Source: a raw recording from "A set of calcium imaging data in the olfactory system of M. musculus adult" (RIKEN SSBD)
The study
Two-photon GCaMP imaging in living adult mice, at several stages of the olfactory system, comparing activity during different nasal airflow (natural breathing, artificial sniffing, continuous flow) and odors at several dilutions.

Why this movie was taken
One recording of that collection, not chosen for what it shows. Olfactory bulb, mitral/tufted cells (inferred: dendrites in glomeruli); GCaMP variant not recorded. Odor valeraldehyde 1:1000 with continuous nasal airflow instead of sniff pulses (both inferred from file labels; the odor itself may be pulsed). A companion recording uses periodic airflow. Both panels show the same 509 x 24 µm strip, 0.66 µm per pixel, enlarged 3x. Top: fluorescence, fixed contrast, lightly smoothed. Bottom: dF/F against the mean of 41-46 s, 4 µm blur: black no change, red +30%, yellow +80%, white +150% or more, blue -25%, cyan -50%. 188 frames, 0.106 s apart, each the mean of 3 scans, covering 41.0-60.8 s of 315 s. Stimulus times are not recorded; the first of six presentations is inferred to start at about 48 s, from other sampled trials. No motion or bleaching correction, so movement or drift can appear as change. No structure is labelled.

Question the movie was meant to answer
Does fluorescence change around the inferred odor time under continuous airflow and, if so, where, when and in which direction?

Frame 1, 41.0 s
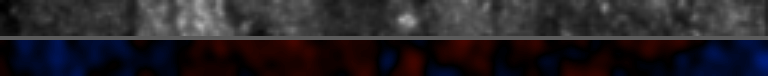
The mitral and tufted cells of the olfactory bulb, here filled with GCaMP, send their apical dendrites into glomeruli. There each tuft receives glutamate from the axons of sensory neurons that share one odorant receptor. Spikes and synaptic input let calcium into the dendrites, so GCaMP brightness follows the bulb's output neurons rather than the nose itself. Periglomerular and short-axon cells inhibit these tufts, so an odor can excite some glomeruli and suppress others.

In other work, airflow alone can drive sensory neurons mechanically, and sniffing packages input into rhythmic bursts. Steady flow removes those pulses, so this recording tests whether valeraldehyde still changes calcium, in which glomeruli and in which direction.

The strip is long enough to cross several glomeruli but cuts only a thin slice of each. A brighter patch about 60 µm wide is probably one glomerulus's dendritic tuft, and a compact spot roughly 10 µm across could be a small cell body or a dense dendritic knot. The network is at its pre-odor baseline, about 7 s before the inferred onset: dF/F shows only weak, broad rises and dips, consistent with spontaneous fluctuation, noise or slight brain movement, and no glomerulus stands out as strongly active.

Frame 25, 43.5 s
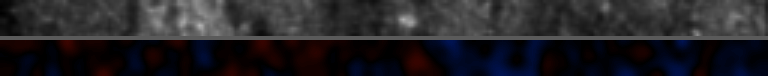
The output neurons stay at rest under the inferred steady airflow, with no sustained calcium change in any putative glomerulus. Weak rises and dips of less than 10% reverse within about a second and move from place to place, so none counts as a response. The bright tuft, for example, is slightly up from 41.1 to about 41.8 s, down from 42.1 to 42.6 s and up again by 43.2 s.

Some of these fluctuations span much of that tuft together. Dendrites in one glomerulus share sensory input and are electrically coupled in other work, so weak spontaneous co-activity is possible. Small shifts in focus or photon noise could look the same. The tuft and the compact spot hold their positions, which argues against large sideways movement but not against slight axial motion.

Any mechanical drive from the airflow is therefore either weak here or already part of the baseline, since dF/F is referenced to this same period. An odor response would need to outlast or exceed this flicker.

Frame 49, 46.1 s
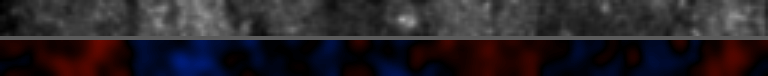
The output neurons are still at baseline about 2 s before the inferred odor, but their weak fluctuations now look organized by glomerulus. The bright tuft and the dimmer patch beside it, roughly 75 µm wide and probably a second glomerulus, both dip at 44.8 s and rise at 45.2 s. More often they part: the dim patch is up and the tuft down at 44.4 and 46.1 s, and at 45.0 s the tuft rises 10% while the dim patch falls 8%. The sign flips at the narrow dark seam between them.

Photon noise should not respect such a border, so I now favor it less for these broad changes than the earlier note did. Shared spontaneous input to all the dendrites of one glomerulus, spread by their coupling, would fit. Slight axial movement could also brighten one structure while dimming its neighbor, so the cause stays open.

Averaged over a glomerulus, all changes stay within about 10% and reverse within roughly a second, so no glomerulus shows a sustained response.

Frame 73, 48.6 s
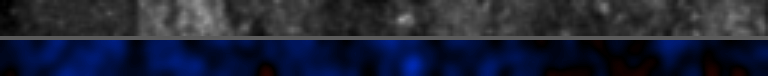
The output neurons show no excitation around the inferred odor onset, but their calcium signal is drifting very weakly downward. The dim putative glomerulus touches baseline until 47.2 s, then stays 4 to 8% low from 47.4 through 48.6 s. This slightly outlasts the one-second flicker, yet it is no larger than that flicker and begins about 0.6 s before the inferred odor, so valeraldehyde is an unlikely cause unless that timing is off.

The bright tuft next to it instead hovers around baseline until 48.4 s. By 48.6 s it also dips, along with much of the strip and most clearly the compact spot, all by about 10% or less.

Such a spread could be early suppression: in other work, short-axon and periglomerular cells recruited by odor inhibit many glomeruli at once. Because the drop crosses glomerular borders, is small and has just appeared, a slight focus shift explains it equally well. Persistence over the next seconds would favor inhibition, though slow focus drift or bleaching would still need excluding.

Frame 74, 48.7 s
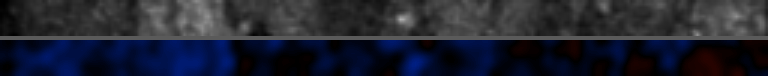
The strip-wide dip does not hold. Within about 0.1 s, most dendrites beyond the bright tuft return to within a few percent of baseline, and those near the far end of the strip rise slightly above it. Inhibition recruited by odor would be expected to last longer, and GCaMP to smooth its release, so this weakens the idea of broad early suppression raised in the last note. A brief focus shift or flicker explains that part better.

The bright tuft and the dim putative glomerulus stay about 6 to 8% below baseline, and the drop ends near the tuft's outer edge. The compact spot is also still slightly low. Lower calcium confined to these two glomeruli could reflect local periglomerular inhibition or less spontaneous input, but neither drop is deeper than the dips seen before, the tuft has been down for only a few frames, and uneven axial movement could do the same. No glomerulus shows clear odor-evoked excitation yet.

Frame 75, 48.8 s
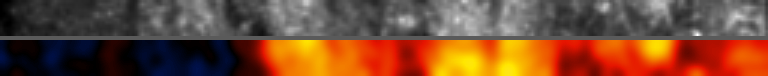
The output neurons beyond the bright tuft now respond strongly, most likely to valeraldehyde. Their GCaMP signal jumps from near baseline to roughly +20 to +65% by region, and to about +85% in places, within about 0.1 s, far above the earlier flicker. Such a synchronous rise suggests a sudden volley of sensory glutamate that depolarizes the tufts and opens calcium channels. If the airflow is steady as inferred, sniff pulses are not needed to trigger it.

The response is patchy: two regions about 50 and 85 µm wide rise most, probably separate glomeruli, while the dendrites between them, including the compact spot, change less. The bright tuft and its dim neighbor stay near or slightly below baseline. The excitation stops sharply at the dark gap on the tuft's other side, as expected if these two glomeruli's receptors respond weakly to this odor. Their dip eases rather than deepens, which weakens the idea of local inhibition.

The tuft and the compact spot hold their positions, arguing against sideways movement. An axial jump remains possible, and persistence would make it less likely.

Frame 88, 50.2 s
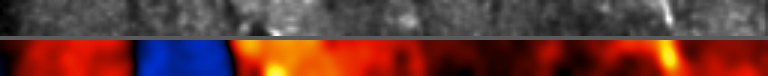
The output neurons fire a strong but glomerulus-specific response, now most likely to valeraldehyde. The dim putative glomerulus, which I took at 48.8 s for a weak responder, was only about 0.1 s late: by 49.0 to 49.2 s its dendrites reach about +150%, among the largest rises in the strip. Its receptor probably reaches threshold slightly later.

Its calcium falls to about +40% by 49.6 s, peaks again at 49.8 s and drops to about +25% by 50.2 s. The glomeruli beyond the bright tuft show a second rise as strong as the first, at 49.6 to 49.7 s. In most of the strip the peaks are about 0.6 s apart, the same as the artificial sniff period of the companion recording, so pulsed odor or residual airflow pulses seem likelier than a network rhythm, though two peaks cannot decide.

The bright tuft is not excited. It falls clearly below its earlier flicker at 49.4 s, reaches −19% at 49.5 s and is still near −16% at 50.2 s, between excited neighbors. Local inhibition or a loss of tonic glutamate would fit. In other work, suppressed mitral and tufted cells usually also receive less glutamate (PMC8059884). The tuft's unchanged position and the opposite signs at glomerular borders argue against movement as the main cause.

A strip about 15 µm wide beside the tuft rises late, from 49.3 s, and has a single broad peak near +36%. The patch past the dark gap and a thin, probably dendritic, process also remain elevated while the broader glomerulus nears baseline.

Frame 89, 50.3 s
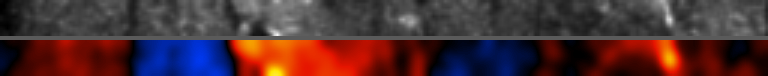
The second wave of calcium is subsiding in the excited glomeruli, probably because the sensory volley has ended and the dendrites are clearing calcium. Within 0.1 s, the dim putative glomerulus falls to roughly half its remaining rise and the broad glomerulus at the far end returns almost to baseline. The patch bordering the bright tuft and the thin process stay clearly elevated at about +40%, so their firing or clearance probably lasts longer.

The bright tuft remains at about −17% while its neighbors decay. Sustained inhibition that outlasts their peak would fit, though reduced tonic sensory input would look similar.

The dendrites between the compact spot and the thin process, a stretch about 70 µm wide, slip slightly below baseline. That could be inhibition unmasked as excitation fades, but so small a dip in one frame matches the pre-odor flicker. Because most of the strip drops together, a slight focus shift may also contribute.

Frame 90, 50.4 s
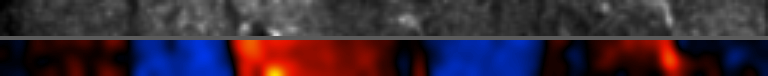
The output neurons beyond the compact spot now appear suppressed, forming a second low-calcium region beside the bright tuft's. Within 0.1 s their dendrites drop from about −5% to −14%, almost uniformly across roughly 75 µm and with fairly sharp edges. That size and glomerulus-like extent make the pre-odor flicker I invoked at 50.3 s less likely. Inhibition by periglomerular or short-axon cells, unmasked as excitation fades, would fit, as would loss of tonic sensory input. The drop continues the smooth decay of the second calcium wave straight through baseline, so no separate abrupt event or focus jump is needed, and the bright tuft holds at about −16% rather than dimming along with the rest.

Excitation keeps fading elsewhere: the dim putative glomerulus is nearly back to baseline and the far-end glomerulus falls slightly below it in places. The patch bordering the bright tuft and the thin process decline too, but stay elevated. Whether the new suppression lasts will decide its meaning.

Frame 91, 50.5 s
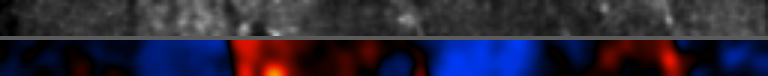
The excitation is withdrawing to a few sites while the second suppressed region holds. The patch bordering the bright tuft, which I treated as one unit, now divides: the roughly 40 µm nearest the tuft stays clearly raised, at about +15 to +25%, while the dendrites beyond it fall from about +15 to +20% nearly to baseline within 0.1 s. The patch may therefore contain two glomeruli, or one whose dendrites differ in firing or calcium clearance. The thin process also remains raised, but the dim putative glomerulus slips just below baseline, within its pre-odor flicker.

Beyond the compact spot, the suppressed glomerulus-like region persists and deepens to about −19%, as inhibition or loss of tonic input would predict. The bright tuft moves the other way, easing to about −11%, so the two suppressed regions are not tied to a single time course. That argues against a uniform focus shift, though uneven axial movement could contribute.

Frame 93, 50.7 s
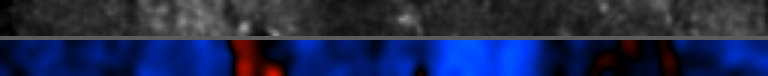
Most output neurons have now fallen below their pre-odor calcium level, while the suppressed glomerulus-like region beyond the compact spot keeps deepening, to roughly −25%. Its steady decline and stable edges still favor inhibition by periglomerular or short-axon cells, or loss of tonic input, over flicker. The bright tuft stays low at about −10 to −14%.

The recently excited dendrites also undershoot: the far part of the patch bordering the bright tuft drops below baseline by 50.6 s, and the dim putative glomerulus dips mildly, to −9%. Feedback inhibition after the volley could do this, but a smaller strip-wide dip at 48.6 s quickly reversed, so a small focus shift may contribute.

The thin process is back to within a few percent of baseline. Excitation survives weakly beside the dark gap, in a strip about 15 µm wide next to the tuft and a small bright structure about 20 µm farther out. So narrow a remnant weakens my suggestion of a second glomerulus there; single dendrites or a juxtaglomerular cell with prolonged calcium now seem likelier.

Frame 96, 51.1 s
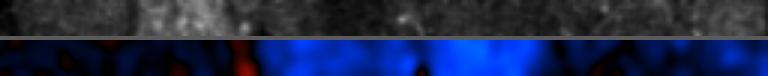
Suppression now appears to be lifting from one side of the dark gap while low calcium spreads on the other. The bright tuft, clearly below its flicker range for most of the past 1.6 s, climbs from about −14% almost to baseline, and the dim putative glomerulus recovers with it. Fading periglomerular inhibition or returning tonic input would fit.

Beyond the gap, the recently excited patch instead sinks to roughly −15 to −20% toward the compact spot, and the suppressed region past that spot holds near −25%. The patch's undershoot, which I suspected at 50.7 s might be partly a focus shift, has lasted and deepened, so feedback inhibition is likelier there. Opposite trends across a stable border argue against uniform movement, though not uneven tilt.

Excitation has gone from the thin process and from the small structure in the excited patch, which now sits below baseline. Only the roughly 15 µm strip beside the tuft stays raised, at about +10%, probably a dendrite or juxtaglomerular cell with prolonged calcium, although tissue movement at the gap's edge could mimic this.

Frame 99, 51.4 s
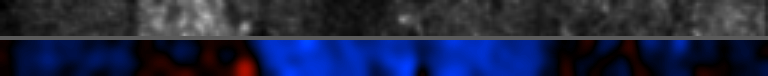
Inhibition, or the loss of tonic input, now persists mainly in the dendrites beyond the dark gap, while the glomeruli on either side settle around their pre-odor level. The bright tuft crosses baseline by 51.2 s and stays slightly above it, but this patchy rise is within pre-odor flicker, so it marks recovery rather than new excitation. Its dim neighbor remains slightly low, with the sign changing at their border, and the far-end glomerulus drifts back toward baseline.

Beyond the gap, the low-calcium zone keeps its outer edges, about 190 µm apart. The region past the compact spot eases from about −25% to −16%, while the recently excited patch holds at about −15 to −20%. Their similar levels could mean shared periglomerular or short-axon inhibition, but the recovery on only one side of the spot already hints at separate control, and slow axial drift remains possible.

The lasting excitation now centers on a small bright structure within the 15 µm strip beside the tuft, still about +15%. It is not the structure in the excited patch that had faded by 51.1 s. It may be a juxtaglomerular cell or dense dendrite with prolonged calcium.

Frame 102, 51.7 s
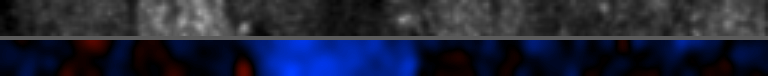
The output neurons past the compact spot regain their pre-odor calcium level, ending about 1.3 s of suppression, while those between the dark gap and the spot remain low. Across roughly 80 µm, the dendrites climb from about −16% at 51.4 s to near baseline, most steeply between 51.6 and 51.7 s, and visibly brighten. Such a rise suggests renewed calcium entry, so tonic firing or spontaneous sensory input has probably resumed as periglomerular or short-axon inhibition fades.

The patch before the spot stays at about −16 to −19%, and the low zone shrinks to roughly 105 µm with its new edge at the spot, which is itself still low. This separation weakens my suggestion at 51.4 s of one shared inhibition; the two are probably distinct glomeruli. Both were excited and then suppressed, so feedback inhibition that lasts longer in the patch would fit, although uneven axial movement could contribute.

Other glomeruli hover near baseline, and the small bright structure beside the tuft stays weakly raised.

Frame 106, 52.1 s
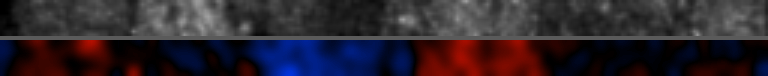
The output neurons past the compact spot now overshoot their pre-odor calcium level, so their recovery has become a weak rebound. The rise starts patchily at 51.8 s, builds through 52.0 s and by 52.1 s fills about 85 µm at roughly +13%. Rebound firing after inhibition would fit, since mitral and external tufted cells can rebound in other work. Renewed sensory input or reduced periglomerular inhibition is also possible. It already exceeds this region's pre-odor flicker of up to +8%, and the steady build-up and glomerulus-like edges favor real activity.

The patch on the other side of the spot stays suppressed but is easing, to around −10 to −12%. Opposite signs across that border support my separation of the two as distinct glomeruli and argue against uniform focus shift, though not uneven axial drift.

The dim putative glomerulus also rises weakly at 52.1 s, too briefly to call a second response, while the bright tuft stays near baseline.

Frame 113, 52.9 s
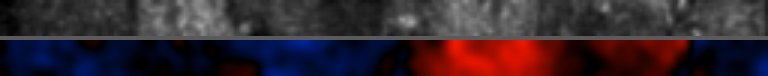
The output neurons past the compact spot keep strengthening their rebound, climbing quickly from +13% to +18% by 52.2 s and then slowly to about +23%, within the same region about 85 µm wide. Having now lasted over a second, the rise outgrows the brief pre-odor flicker. Its slow ramp, unlike the abrupt jump at 48.8 s, suggests gradually increasing asynchronous firing rather than a new sensory volley. Rebound excitability or release from periglomerular inhibition would fit, as would a delayed or odor-off response, since odor offset is unknown.

The adjoining dendrites toward the far end, probably the broad glomerulus excited earlier, join weakly from 52.3 s, at about +5% and about +10% around the thin process, with a sharp outer edge. On the other side of the spot, the patch stays low, wavering around −5 to −13%, so its suppression outlasts its neighbor's by more than a second. The bright tuft and its dim neighbor drift slightly low, so the latter's rise at 52.1 s was only flicker. Slow, uneven axial drift remains possible.

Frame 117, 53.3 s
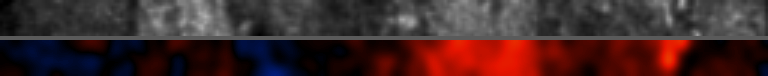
The late activity now draws in a single fine element: calcium in the thin process near the outer edge of the broad far-end glomerulus climbs from about +10 to +25%, and near +40% at its brightest point, within 0.4 s. This process also stayed raised after the first response, so it probably belongs to an especially excitable dendrite or juxtaglomerular cell firing again, from rebound or renewed input. A slight sideways shift of so thin a structure could mimic this, although the neighboring tissue stays put.

The rebound past the spot instead levels off near +25%, suggesting that calcium entry and clearance roughly balance. The compact spot itself joins at about +10%.

On the other side of the spot, suppression finally retreats: by 53.1 s most of the patch reaches baseline, while dendrites by the dark gap remain only a few percent low. Fading feedback inhibition would fit. The bright tuft and the dendrites at the very far end also drift up toward baseline, so a small focus change may contribute to these weaker rises.

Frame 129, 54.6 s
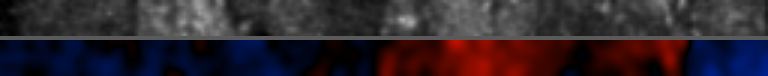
The output neurons past the compact spot begin to lose their rebound. Their calcium holds near +21 to +28% until 54.1 s, when it peaks, then falls to about +14% by 54.6 s, most clearly on the side facing the broad far-end glomerulus. Firing has probably slowed, so clearance now exceeds calcium entry. This decline after about 2.5 s fits waning rebound or a fading late response better than another sensory volley. Slow axial drift could still contribute.

The thin process stays near +20%, and up to +40% at its brightest point, through 54.3 s before easing as well. Just beyond it, dendrites at the very far end slip to about −8%, with a sharp border at the process. Their rise at 53.3 s was therefore only flicker. The new dip could be weak local inhibition, but it barely exceeds their pre-odor range.

Between the dark gap and the spot, the patch hovers around baseline, so its suppression has largely ended, while the compact spot stays about +10%. The bright tuft wavers slightly low without a sustained response.

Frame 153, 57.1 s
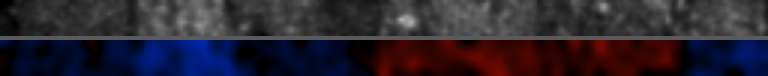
The output neurons past the compact spot settle to a lower plateau before fading further. Their calcium holds at about +11 to +19% from 54.7 to 56.8 s without regaining the earlier +25%, then slips to about +8% by 57.1 s. More than five seconds of raised calcium means entry has stayed above its pre-odor rate, probably through sustained asynchronous firing from late excitation or reduced periglomerular inhibition rather than a brief post-inhibitory rebound. The compact spot holds about +10% for much of this time and ends level with the region beside it.

The broad far-end glomerulus stays weakly raised. The thin process fades around 55.4 to 55.8 s, while a second fine structure about 8 µm farther out stays raised. The process is raised again by 56.2 s, so the two probably belong to different dendrites or cells. The tissue beside them holds its position, which makes a sideways shift unlikely. The dendrites at the very far end stay about 3 to 9% low; weak inhibition, bleaching and uneven axial drift all fit.

The bright tuft falls to about −12% at 57.0 to 57.1 s, after hovering at baseline, too briefly to count as renewed suppression.

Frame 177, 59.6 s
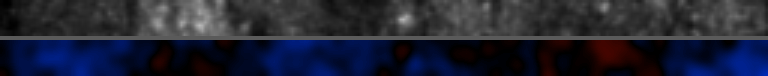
The output neurons past the compact spot finally lose their late activity, about 7 s after it began. Their calcium briefly reaches about +14% at 57.5 s, with an edge against the far-end glomerulus, which has fallen to baseline. It then sits near +3 to +8% until 59.1 s, no longer separable from pre-odor flicker except by its persistence, and returns to baseline by 59.2 s. Clearance has probably caught up as asynchronous firing, or the late excitation sustaining it, faded. Slow focus drift could still contribute.

The dim putative glomerulus is mostly 5 to 12% low but touches baseline around 59.2 s, so weak inhibition, reduced tonic input and drift remain possible. Dendrites at the very far end also stay slightly low; the bright tuft's recovery argues against uniform bleaching as the cause.

That tuft swings from −11% at 57.1 s to +9% and back to −13% within 0.8 s, so its drop at 57.1 s was a fluctuation rather than lasting suppression. The weak far-end rise and the patch's dip of about 8% before the spot at 59.6 s are too brief to count as new responses.

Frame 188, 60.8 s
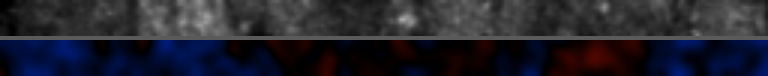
The output neurons have largely returned to pre-odor activity, with only glomerulus-scale flicker left. The dendrites past the compact spot rise together by about 7% at 60.4 s but are back at baseline by 60.8 s, which is within their pre-odor flicker and does not count as renewed firing. The fine structure just beyond the thin process, not the process itself, flashes to about +20% at 60.3 to 60.4 s while the tissue around it keeps its place, so a brief event in a single dendrite or cell is possible. The bright tuft dips to −14% and partly recovers, and the patch before the spot regains baseline. The dim putative glomerulus and the very far end stay about 5 to 10% low, from reduced tonic input, weak inhibition, bleaching or drift.

For this presentation, calcium does change under inferred continuous airflow: patchy excitation from 48.8 s, suppression in some glomeruli, then slower late activity past the spot. Valeraldehyde is the likely cause, but with one trial and no stimulus record, that remains an inference.

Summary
Mitral and tufted cell dendrites receive glutamate from olfactory sensory neurons within glomeruli, while periglomerular and short-axon cells can inhibit them. GCaMP reports the resulting calcium. From 41.0 to 48.7 s these output neurons showed only brief fluctuations within about 10%, some following putative glomerular borders. At 48.8 s calcium jumped by about 20 to 65% in several regions beyond the bright tuft. The dim putative glomerulus followed 0.1 s later and reached about +150% by 49.2 s. A second, equally strong peak came about 0.6 s after the first, at 49.6 to 49.8 s. The bright tuft was not excited and fell to about −19% by 49.5 s, recovering by 51.2 s. Excitation then faded, and the dendrites past the compact spot dropped to about −25% by 50.7 s. They recovered at 51.7 s, then stayed above baseline, at up to about +28% (54.1 s), declining until about 59 s. The patch before the spot remained low until about 53 s. By 60.8 s only weak changes remained. Inhibition, altered sensory input and rebound firing are plausible causes, but none was measured directly.

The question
Partly answered. Fluorescence clearly changes soon after the inferred odor time of about 48 s. It first rises abruptly and patchily beyond the bright tuft (48.8 s), then in the dim putative glomerulus (48.9 s), with a second peak at 49.6 to 49.8 s. The bright tuft falls from 49.4 s, and a wider decrease, strongest past the compact spot, follows by 50.7 s. That same region carries the slower late rise (from 51.8 s). Size, persistence and stable borders favor neural activity over noise or movement. The companion recording with periodic airflow shows the same sequence in the same places: a double peak, suppression past the spot and a late rise there, which makes a chance focus shift unlikely. There, the bright tuft and several other regions also swing by about ±20% at the sniff rate before the odor. Those swings are absent here, as expected under steady flow. With one presentation, no stimulus record and inferred airflow, the movie cannot prove that valeraldehyde caused the changes.

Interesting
1. The region past the compact spot is excited, suppressed, then active for about 7 s. This could reflect feedback inhibition followed by disinhibition, rebound or an odor-off response. I am sure of the sequence, which recurs in the companion recording, and unsure of the cause. Repeating trials with varied odor duration and locally blocking GABA receptors would help.

2. The bright tuft falls while neighbors on both sides are excited, suggesting lateral inhibition or reduced tonic sensory input. In other work, suppression in mitral and tufted cells nearly always comes with reduced glutamate (PMC8059884), which favors reduced input. I am moderately confident that the drop is neural, since opposite signs meet at stable borders, but with sniff pulses the companion shows only a weak drop averaged over sniffs. Imaging glutamate alongside dendritic calcium, or silencing short-axon cells, could separate these causes.

3. Two peaks about 0.6 s apart occur under supposedly steady flow. That matches the companion's artificial sniff period, so pulsed odor or leftover airflow pulses are likely, though residual breathing or a network rhythm remain possible. Recording breathing, nasal pressure and odor concentration across all six presentations would test this, with a structural reference channel to exclude axial movement.

